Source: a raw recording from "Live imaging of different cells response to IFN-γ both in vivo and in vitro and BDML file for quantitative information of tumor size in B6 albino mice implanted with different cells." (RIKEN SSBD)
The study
Mouse tumour lines carry an interferon sensing probe. Here GAS elements, which respond to IFN-γ, drive an mCherry-Akaluc luciferase fusion; constitutive PGK drives nuclear Turquoise-GL as a reference (not shown). Cells were implanted subcutaneously in B6 albino mice. Knockouts (Ifngr1, IFN-γ receptor; Gnaq, Gq alpha subunit) are in the implanted cells, not the hosts.

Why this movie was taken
One of a series in which cohorts were imaged on successive days, so movies of one cohort are not independent; this is BrafV600E melanoma, day 7. Anaesthetised mice lie in two rows: upper, parental (left) and Gnaq-/- (right); lower, Ifngr1-/- (left) and Gnaq-/- Ifngr1-/- (right). Sides are inferred, probably three positions each; one upper position is empty. Left panel: lit reference image, in which strong luminescence can show. Right: luminescence of the same field (black-red-yellow-white, square-root scale, baseline-subtracted, smoothed, fixed contrast). 109 frames, 30 s apart, 0 to 53.9 min; nominally 500 µm per pixel (unverified). Frames 11-18 are black, filling a pause (4.5-8.8 min) when AkaLumine-HCl was probably injected intraperitoneally. Light needs substrate, so changes mainly reflect its supply; brightness also depends on tumour size and depth.

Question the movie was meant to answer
Where and when does luminescence appear after substrate, and does it differ between tumour genotypes?

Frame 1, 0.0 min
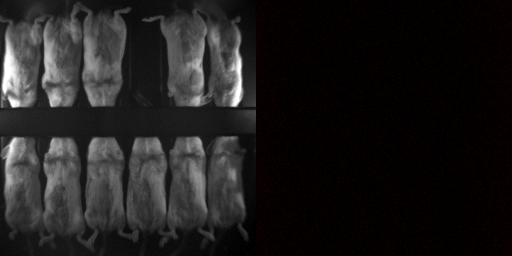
Eleven anaesthetised B6 albino mice, five above and six below, lie with their noses toward the central bar, each expected to carry a subcutaneous BrafV600E melanoma seven days after implantation. In such tumours, infiltrating T and NK cells are the usual source of IFN-γ. The cytokine binds IFNGR1/IFNGR2 on the melanoma cells, JAK1/2 phosphorylate STAT1, and STAT1 dimers bind the GAS elements, here driving mCherry-Akaluc. Akaluc then oxidises AkaLumine using ATP and oxygen, emitting red to near-infrared light that crosses tissue well, helped by the unpigmented skin.

The hosts can still make and sense IFN-γ; only the implanted cells differ. Ifngr1-/- tumours should be blind to the cytokine, so light from them would point to leaky or IFN-γ-independent GAS activity. Gnaq loss tests whether Gq signalling alters the response, directly or by changing how many immune cells arrive. The empty upper position probably leaves the Gnaq-/- group with two mice.

For now no animal emits detectable light, as expected before substrate. Akaluc made over preceding hours or days may already sit in the tumour cells, so darkness says nothing yet about IFN-γ exposure. It does show that no strong signal remains from any earlier imaging session.

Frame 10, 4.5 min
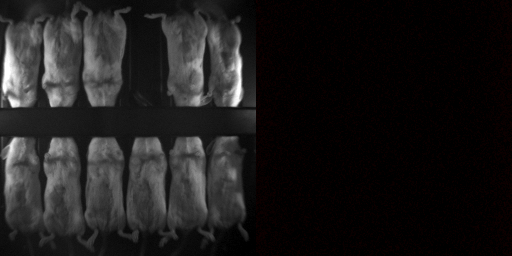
The melanomas stay dark through these 4.5 minutes in every genotype group, as expected if Akaluc has no AkaLumine to oxidise. Any IFN-γ-driven transcription in the receptor-bearing tumours could be continuing unseen, because without substrate newly made enzyme adds no light. The mice keep their posture, consistent with steady anaesthesia, so later signals should be traceable to the same animals.

One earlier point needs softening: the luminescence is baseline-subtracted, so a weak, steady glow left from a previous session could have been removed. What these frames exclude is a signal that rises or falls appreciably before substrate. That gives each animal its own flat reference: light appearing after the pause would most simply mean AkaLumine reaching Akaluc already in the tumour cells, since making new enzyme through STAT1, transcription and translation normally takes hours.

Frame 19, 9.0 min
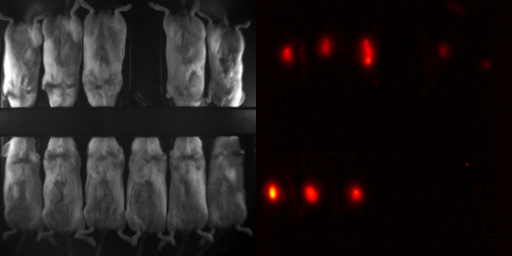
AkaLumine has now reached the tumours, and Akaluc already inside the melanoma cells is oxidising it. Light appeared during or just after the pause, when the mice also shifted slightly as if handled for injection, so its true onset is hidden. Minutes are too short for new STAT1-driven enzyme; this is stored reporter meeting substrate, as compact trunk foci that fit local tumours.

All three parental mice glow, one with two lobes, perhaps uneven growth or perfusion; both presumed Gnaq-/- mice are fainter. Unexpectedly, the three presumed Ifngr1-/- tumours include the brightest, while the double knockouts show no focus beyond an isolated speck, probably detector noise. If the layout is right, GAS activity here does not require IFNGR1: type I interferon acting through STAT1, or leaky expression, could drive it. The inferred sides could be wrong, and tumour size, depth, clonal reporter level or early substrate delivery could also contribute, so Gnaq dependence remains tentative.

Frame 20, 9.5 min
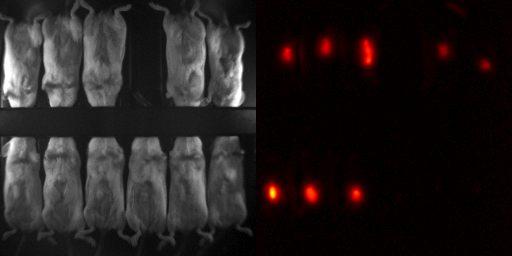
AkaLumine is still arriving, fastest in the two presumed Gnaq-/- tumours. Within 30 seconds the inner one nearly triples its light and the outer one rises more than sixfold, so a focus that was barely visible now matches its neighbour's peak. Other tumours are filling too: the middle parental gains over half, the elongated parental over a third, and the middle and innermost Ifngr1-/- tumours about a fifth. Only the outermost Ifngr1-/- tumour, the brightest, is nearly level. Akaluc content cannot rise this fast through transcription, so substrate is probably still moving from peritoneum to blood to tumour, with the Gnaq-/- mice earliest on that curve. They may have been injected last, or their tumours may be less well perfused.

This weakens my earlier comparison: the Gnaq-/- faintness at 9.0 min was at least partly timing. The same caution applies to the double knockouts, which show no clear focus but could have been injected late too. The isolated speck has vanished, supporting detector noise. Genotypes are best compared at each tumour's own maximum.

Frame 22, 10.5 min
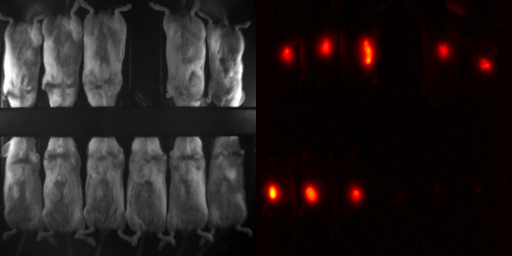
AkaLumine delivery is still the main thing changing, and no longer mainly in one genotype. Over this minute light output triples in the inner Gnaq-/- tumour and quadruples in the outer one, so both approach the outermost parental tumour and the case that Gnaq loss itself left them with little reporter weakens. The middle parental tumour doubles, the elongated one gains about two-thirds and the outermost about two-fifths. The middle Ifngr1-/- tumour gains a third, while its two neighbours change by about a tenth or less, so supply and use may be closer to balance there.

All three double knockouts now show barely visible traces that strengthen through this minute, slightly to the same side of the midline as the lower-row tumours. That shared position makes weak tumour light more likely than noise, so "no clear focus" should become "very weak foci". Their cells may hold little Akaluc, or be few or late in receiving substrate. AkaLumine also gives faint liver background in mice (PMC7660630), which these traces alone cannot exclude.

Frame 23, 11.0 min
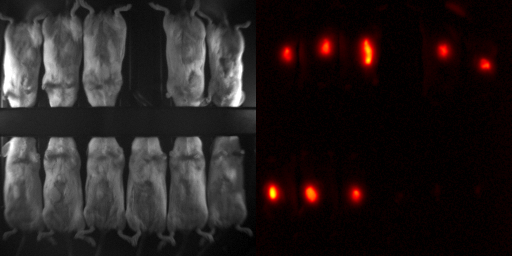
AkaLumine delivery is still raising light in nearly every tumour. Within 30 seconds both presumed Gnaq-/- tumours gain about a third and the elongated parental more than a quarter; the middle parental gains about a fifth and the outermost about a tenth. Among the presumed Ifngr1-/- tumours the outermost is level and the others rise modestly. Mice of one genotype therefore sit at different points on the uptake curve, so timing is not simply a genotype trait. The elongated tumour's whole length gains together, with the lobe nearer the head staying brightest, as expected if substrate rises through a shared blood supply and that lobe holds more Akaluc-rich cells, is better perfused or lies closer to the skin.

The double-knockout traces also gain, by about a fifth to a third, from hundreds of times less light. Their shared rise fits substrate reaching a very small reporter store, but late delivery remains possible. The inner Gnaq-/- mouse's trunk has a very faint, body-bounded glow, probably scattered tumour light or substrate background, so such weak light cannot yet be assigned firmly to tumour Akaluc.

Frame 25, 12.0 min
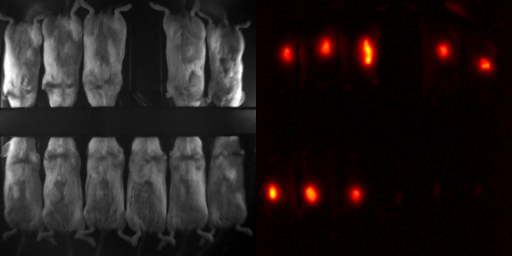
AkaLumine supply still outpaces its use in both presumed Gnaq-/- tumours, which gain about a third (inner) and nearly half (outer) over this minute. All three parental tumours gain too, by roughly 13 to 18%, and in the elongated one the tailward lobe has caught up, its peak now equal to the headward lobe's. That uneven filling favours slower perfusion or diffusion into the tailward tissue over a fixed difference in Akaluc content. The outermost Ifngr1-/- tumour has stopped rising and slips by about 6%, perhaps already past its substrate maximum, while the middle one still rises slightly. Light without IFNGR1 is not a brief arrival pulse.

The double-knockout traces strengthen by about a quarter to a half and begin to look like small fixed foci. The inner Gnaq-/- mouse's body glow is also clearer, especially on the flank facing the elongated parental tumour across the empty position, which suggests light reflected from that neighbour. Such stray light could also contribute to the double-knockout traces, so they do not yet establish tumour Akaluc.

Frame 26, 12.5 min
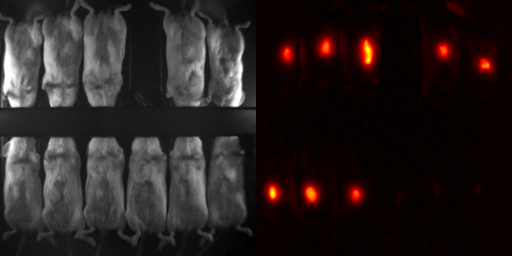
AkaLumine is still accumulating in most tumours, even over this half minute. The middle parental and both presumed Gnaq-/- tumours each gain about 11 to 13%, and the elongated and outermost parental tumours about 5%. These steps are smaller than in the first minutes, as expected while substrate leaves the peritoneum, but they continue in one direction and exceed the few per cent by which neighbouring frames flicker.

The presumed Ifngr1-/- tumours are mixed: the outermost edges down by about 2%, the others still rise. They keep emitting strongly, so their reporter store still needs an explanation other than IFNGR1 signalling, if the layout is right. The double-knockout traces gain by roughly a fifth to a third, continuing their rise from 12.0 min while the outermost Ifngr1-/- tumour in the same row slips. Light leaking from that row should not behave this way, so the traces more probably reflect substrate meeting a very small reporter store, with late delivery and low tumour burden still possible.

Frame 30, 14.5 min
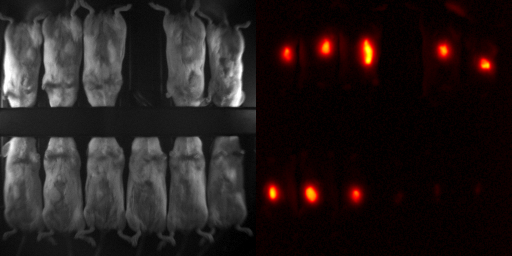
AkaLumine supply still exceeds use by Akaluc in the upper-row tumours. Over these two minutes the presumed Gnaq-/- tumours gain 30 to 40%, the middle parental about 30%, the elongated parental about 15% and the outermost about 10%. Both Gnaq-/- tumours now outshine the outermost parental, so Gnaq loss alone has not left the melanoma cells without reporter.

The elongated parental tumour brightens along its whole length, its two lobes staying close to equal. Once the tailward tissue had caught up, both parts apparently followed the same rising supply.

The presumed Ifngr1-/- tumours are further along: the outermost has fallen another 8%, the innermost is level and the middle one still gains about 12%. The double-knockout traces rise by 20 to 50%, fastest in the innermost mouse, so substrate is still reaching them. Late delivery is therefore not excluded, but they remain far below every other group, which fits few tumour cells or little reporter.

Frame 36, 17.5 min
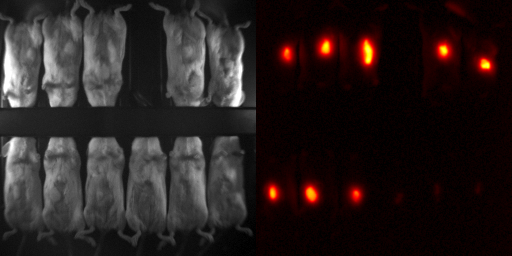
The upper-row tumours are still filling with AkaLumine. Over these three minutes both presumed Gnaq-/- tumours gain about half again, now close to the middle parental, which itself gains over a third; the outermost and elongated parental tumours rise more slowly, by 12 to 18%. Substrate supply, not new Akaluc, remains the likely driver, because the rise is a smooth continuation of the first minutes.

The presumed Ifngr1-/- tumours have left this rising phase. The middle and innermost ones are level, and the outermost has lost another 11%, so in that mouse AkaLumine probably leaves or is consumed faster than it arrives. The earliest tumours to light are thus the first to level or fall, as expected from staggered injection or faster delivery.

The double-knockout traces keep rising, by 20 to 40%, while the neighbouring Ifngr1-/- tumours do not. Faint light also persists around the hind feet of the Gnaq-/- mice, away from their trunk foci, and is probably reflected or scattered tumour light.

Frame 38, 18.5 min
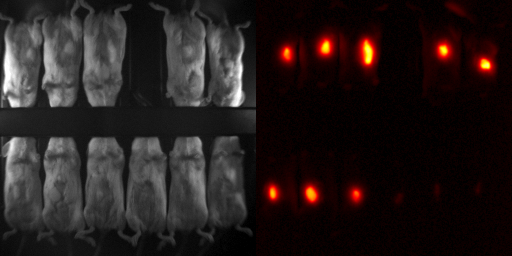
AkaLumine delivery still lifts the outer presumed Gnaq-/- tumour, by nearly a fifth in this minute, and the outermost parental, by about a quarter. The elongated and middle parental tumours gain only 5 to 7% and the inner Gnaq-/- tumour is nearly level, so these may be nearing balance between supply and use. The presumed Ifngr1-/- tumours are level or slightly down.

Enzyme saturation is another way light can flatten. AkaLumine-HCl saturates native firefly luciferase at far lower concentrations than D-luciferin, with a Michaelis constant near 2 against 107 µM (PMC4911627), although Akaluc in tumour cells may differ. Tumours that still change are probably not saturated, because light could then hardly follow substrate. Each tumour's own maximum is therefore the fairer point for comparing genotypes, though tumour size and depth still intervene.

The innermost double-knockout trace rises by about a tenth and the outer two are level. With the outer two no longer climbing, little Akaluc or few tumour cells becomes likelier there than slow substrate.

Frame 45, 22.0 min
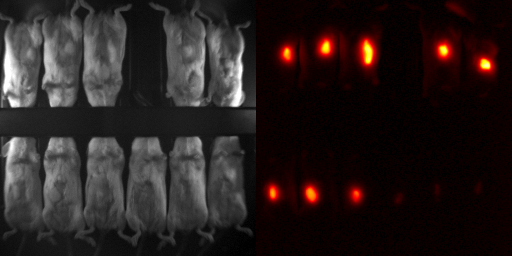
The tumours now move in opposite directions, each apparently following its own AkaLumine curve. Over these 3.5 minutes the two presumed Gnaq-/- tumours and the outermost parental gain 20 to 24%, while the middle and elongated parental tumours are nearly level. The outermost and middle Ifngr1-/- tumours lose about 11%, and the innermost is nearly level. A decline in one row while another still rises argues against a shared change in imaging and favours unequal injection time or clearance.

Pale trunk patches overlie the parental foci and the inner Gnaq-/- focus in the lit view, the longest matching the elongated focus. They were absent before substrate and strengthened as the tumours lit, so they are mainly luminescence showing through and say nothing independent about tumour size.

The innermost double-knockout trace gains nearly a third, concentrated in a small core, while the outer two are nearly level. Its continued rise beside falling Ifngr1-/- tumours makes stray light from them an unlikely source; a small or reporter-poor tumour with slow substrate delivery fits better.

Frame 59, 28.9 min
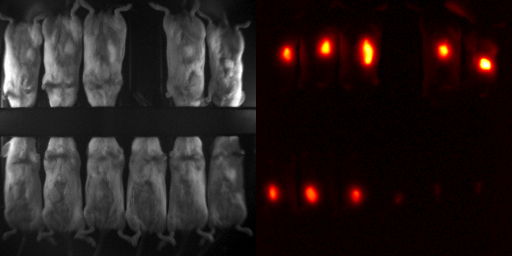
AkaLumine supply now separates the tumours sharply. The outer presumed Gnaq-/- tumour gains about 40% over these seven minutes and well exceeds its neighbour, which has turned down by about 8%. The three parental tumours stay on a broad plateau, so their cells keep enough substrate, ATP and oxygen. The presumed Ifngr1-/- tumours fall clearly, the outermost and middle by a quarter and the innermost by a seventh. In other mice given AkaLumine intraperitoneally, Akaluc light from cells in the lung peaked within about 5 min and then dropped rapidly (PMC8803776), so early decline needs no change in interferon signalling.

The double knockouts also diverge. The innermost gains slightly, in both its core and the diffuse light around it, while the outer two lose 10 to 20%. The innermost is therefore still receiving substrate, more like a slowly supplied small tumour than liver background clearing. Having little Akaluc would not by itself make light fade sooner, so fading in the outer two more simply reflects substrate loss.

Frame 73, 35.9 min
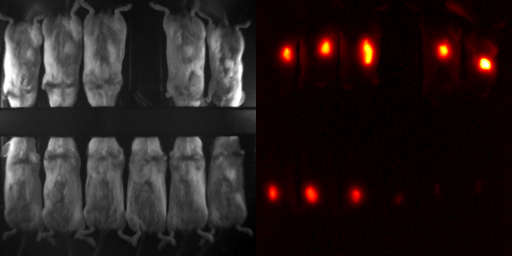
AkaLumine loss is now clear in the presumed Ifngr1-/- tumours: each falls by about a fifth over these seven minutes, far more than the 1 to 2% by which neighbouring frames flicker. The middle and elongated parental tumours have also turned down, by about 15 to 17%, and the inner Gnaq-/- tumour by about 5%, while the outermost parental holds. The outer Gnaq-/- tumour reaches its maximum near 35 min and then begins to ease. Because receptor-bearing tumours decline too, loss of IFN-γ sensing is not needed to explain it. Falling substrate is the likely cause, with the lower row further along its clearance curve, perhaps because those mice were injected earlier; slower tumour blood flow under anaesthesia could contribute.

The outer two double-knockout traces also fade, by about a fifth to a quarter, alongside the Ifngr1-/- tumours. The innermost peaks near 33 min and ends about where it began. Two mice given the same cells thus follow different time courses, which points to delivery rather than genotype.

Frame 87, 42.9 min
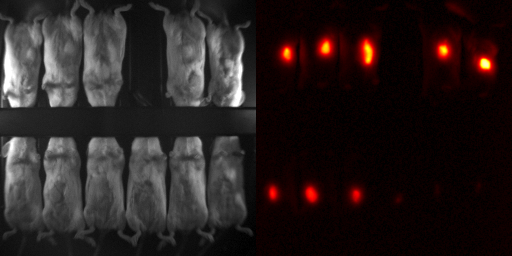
AkaLumine supply is now falling behind use or clearance in most tumours. Over these seven minutes the presumed Ifngr1-/- tumours lose a further 21 to 26%, the elongated parental about 22%, the outer Gnaq-/- about 15%, and the middle parental and inner Gnaq-/- tumours 7 to 9%. The outermost parental fluctuates but ends about level. Decline in nearly every group fits substrate clearance, with lost perfusion or oxygen under anaesthesia as another possibility.

All three presumed Ifngr1-/- foci now peak below every upper-row focus, although one was the brightest at 9.0 min. That early ranking cannot compare reporter content, and neither can the present one, since the lower row began falling earlier. Partly IFNGR1-dependent reporter expression would fit the late order, but so would injection time, tumour size or depth. The double-knockout traces fade by a fifth to a third, now including the innermost, so all three are past their maxima while still very far below the other groups.

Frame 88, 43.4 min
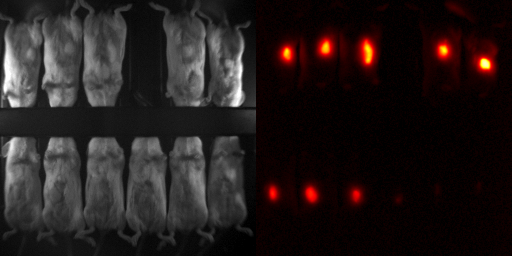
The tumours show little change over this half minute. Parental, presumed Gnaq-/- and presumed Ifngr1-/- foci keep their brightness and shape within a few per cent, apart from a rise of about 8% in the fluctuating outermost parental tumour, so Akaluc in these melanoma cells still has AkaLumine, ATP and oxygen. The mice hold their posture, with at most slight differences along the trunk that breathing could cause, so no animal's signal is being altered by movement.

Thirty seconds is too short to follow the slow substrate decline of the preceding minutes, but there is no abrupt drop of the kind a sudden loss of tumour blood flow might produce. The presumed Ifngr1-/- foci still peak below the upper-row foci, and the double-knockout traces stay very faint, the innermost keeping its small core. Both differences therefore persist without new evidence to separate reporter content from tumour size, depth or injection time.

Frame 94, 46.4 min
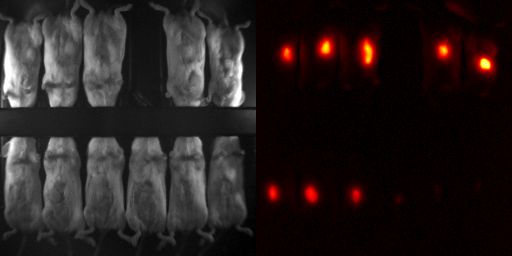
AkaLumine continues to run down slowly. Over these three minutes the inner Gnaq-/- tumour loses about 13% and the outer one 8%, and the middle and innermost Ifngr1-/- tumours about 9 to 13%, all without any change of posture. Akaluc loss by protein turnover would normally be slower, so falling substrate is likelier, or declining perfusion and oxygen under anaesthesia.

The outermost parental tumour behaves differently. It loses about a third of its light, mostly in the last 90 seconds, but a similar dip near 42 min reversed within about a minute. It may therefore be a passing change in local blood flow, oxygen or light path rather than the start of lasting loss; the mouse's outline does not move. The middle parental tumour is also unsteady and ends about 12% higher, and the elongated one is slightly lower.

The double-knockout traces remain near the detection limit. Because receptor-bearing and receptor-lacking tumours both decline, loss of IFN-γ sensing is not needed to explain it, and late brightness rankings mix reporter content with position on each animal's substrate curve.

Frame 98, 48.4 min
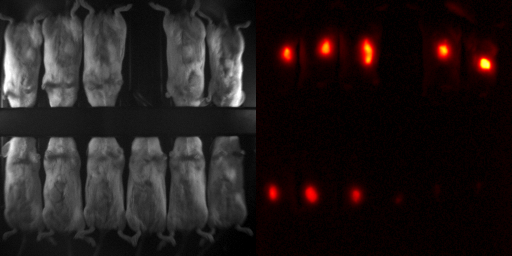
The middle parental tumour loses light most clearly, falling by about a quarter in steady steps over these two minutes after its recent rise. Its unsteady course is faster than substrate clearance elsewhere, so a local change in perfusion, oxygen or light path is as likely. The outermost parental tumour does not fade further, as expected if its drop before 46.4 min was a fluctuation.

The elongated parental tumour becomes more two-lobed, its waist dimming by about a fifth while the tailward lobe loses less than a tenth and the headward lobe about 15%. The change builds over several frames, so a single breath cannot explain it. The tissue between the lobes could be losing substrate or oxygen sooner, or the overlying tissue could be changing the light path.

The inner Gnaq-/- tumour is level, the outer one loses about 9% and the presumed Ifngr1-/- tumours 7 to 14%, continuing the slow decline in AkaLumine. The double-knockout traces stay near the detection limit, leaving the genotype comparison unchanged.

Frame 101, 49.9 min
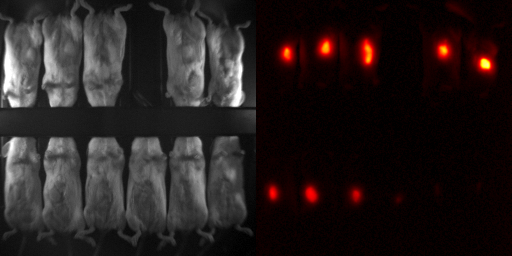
The elongated parental tumour changes most over these 1.5 minutes, losing about 12% of its light. Its tailward lobe dims by about a fifth while the waist stays at its lowered level, so the two lobes look joined again because the tailward lobe has come down, not because the waist has recovered. The region of reduced output has thus moved or spread tailward, which could follow changing local perfusion, oxygen or light path; a single breath would not shift it in steps.

The middle parental tumour regains about a tenth and the outermost a few per cent, so their recent losses are not steady decline. The outer Gnaq-/- tumour is level, while the inner one and the presumed Ifngr1-/- tumours ease down by about 3 to 9%, consistent with slow AkaLumine loss. The double-knockout traces stay near the detection limit, with only the innermost keeping a recognisable core. Their gap from the other groups persists, but it still cannot separate low reporter content from small or deep tumours.

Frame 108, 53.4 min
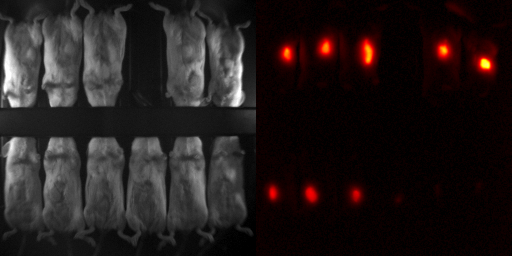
AkaLumine continues to run down slowly, while the stored Akaluc still emits in every clearly lit tumour. Over these 3.5 minutes both Gnaq-/- tumours lose 6 to 9% and the outermost and middle Ifngr1-/- tumours about a tenth. The middle parental loses about a fifth, mostly in the last minute, and the innermost Ifngr1-/- regains about a tenth. The elongated parental tumour's waist brightens again and its light becomes even along its length, so its earlier two-lobed look was a temporary change over several minutes, not lasting tissue loss.

The double knockouts remain near the detection limit, the innermost keeping its small core. Their gap from the presumed Ifngr1-/- tumours cannot come from unequal IFN-γ sensing, because both should lack the receptor. The bright Gnaq-/- tumours also show that losing Gnaq alone does not abolish light. The deficit could therefore reflect combined loss, fewer engrafted cells, or a clone with little baseline reporter. Tumour size and the nuclear Turquoise-GL reference would help separate these. So far, genotype differences in light cannot be read directly as differences in IFN-γ exposure.

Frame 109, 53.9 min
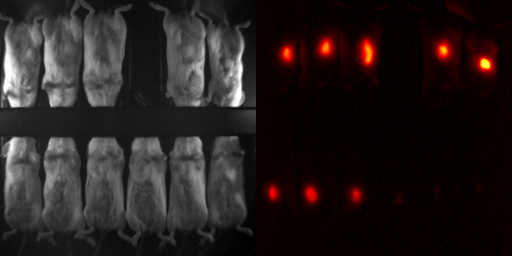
The stored Akaluc shows no clear change in output over this last half minute. The outermost parental tumour is about a tenth dimmer, within its habitual flicker, and both Gnaq-/- tumours are level. The middle parental tumour stays at its lowered output. The mice keep their posture apart from small trunk differences that breathing could cause.

About 45 minutes after the pause, the eight clearly lit tumours still have enough AkaLumine, ATP and oxygen to emit, but none is at its maximum: the parental and Gnaq-/- tumours retain about half to two-thirds of their highest light, the presumed Ifngr1-/- tumours only about a quarter to two-fifths. Rapid onset and slow run-down are expected from enzyme made beforehand meeting a transient substrate. The Ifngr1-/- foci end dimmer than the upper-row foci, which could include a missing IFN-γ contribution, but their earlier decline means the final ranking exaggerates any difference in reporter. The double knockouts are also past their maxima and stay near the detection limit, where low reporter and few tumour cells remain inseparable.

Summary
IFN-γ acting through IFNGR1, JAK1/2 and STAT1 can switch on GAS-driven Akaluc in melanoma cells, but the light appears only when AkaLumine, ATP and oxygen reach that stored enzyme. All tumours were dark from 0 to 4.5 min. By 9.0 min the parental and presumed Ifngr1-/- tumours glowed and the presumed Gnaq-/- tumours were fainter; onset was hidden by the pause. Each tumour then rose and fell on its own schedule. The Ifngr1-/- tumours peaked at about 11 to 16 min. The middle and elongated parental and inner Gnaq-/- tumours peaked at about 24 to 30 min, and the outer Gnaq-/- tumour near 35 min. The outermost parental tumour fluctuated on a plateau from 22 to about 45 min. The elongated parental tumour's tailward lobe caught up with its headward lobe by 12.0 min.

By 53.9 min the Ifngr1-/- tumours kept about 24 to 40% of their peak light and the upper-row tumours about 46 to 64%. The double knockouts rose to very low maxima, at about 20 min in two and 33 min in the innermost, then fell too. Minutes-scale changes mainly report substrate supply and clearance, not new IFN-γ signalling.

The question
Partly. Where: compact trunk foci, consistent with the implanted tumours (11.0 min). When: during or just after the pause, by 9.0 min, with the exact onset unseen. By genotype: eight parental, Gnaq-/- and Ifngr1-/- mice were clearly lit, while all three double knockouts stayed barely visible (11.0, 18.5 and 53.9 min), at their own maxima about a hundredfold below the Ifngr1-/- average. That gap is the only robust difference here. The bright Gnaq-/- tumours peaked within the parental range. Ifngr1-/- maxima were lower on average but overlapped the parental range, and their late dimness partly reflects earlier decline. Inferred sides, two or three mice per group, unknown injection times and uncorrected tumour size or depth prevent reading this as IFN-γ response.

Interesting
Presumed Ifngr1-/- tumours emit strongly. Type I interferon, which can also activate GAS through STAT1 homodimers (PMC5985295), leaky reporter expression or incomplete knockout could explain it. I am confident of the light, less so of genotype and cause. Genotyping, IFN-γ treatment of the cells in vitro and IFNAR1 or IFN-γ blockade in vivo would test it.

Presumed double-knockout tumours are far dimmer than Ifngr1-/- ones, although both should lack the receptor. The same cohort's day-3 recording shows small foci at these trunk sites and a gap of roughly 17-fold, so weak tumour light is likelier than stray light or a missed injection. In another cohort on day 7, however, one presumed Ifngr1-/- tumour was as dim as the double knockouts. Gnaq loss might reduce receptor-independent reporter activity or engraftment, or the clone might have low baseline. Turquoise-GL normalisation, tumour weights, independent clones and Gnaq re-expression would separate these; histology would show whether the innermost mouse's core is tumour.

Ifngr1-/- tumours peaked and fell before the others. On day 3 the same group peaked at about 28 to 46 min, overlapping the upper row, so genotype alone does not set this timing. Injection order or perfusion is likelier, with moderate confidence. Randomised positions, logged injection times, perfusion imaging and a constitutive Akaluc control would test it.

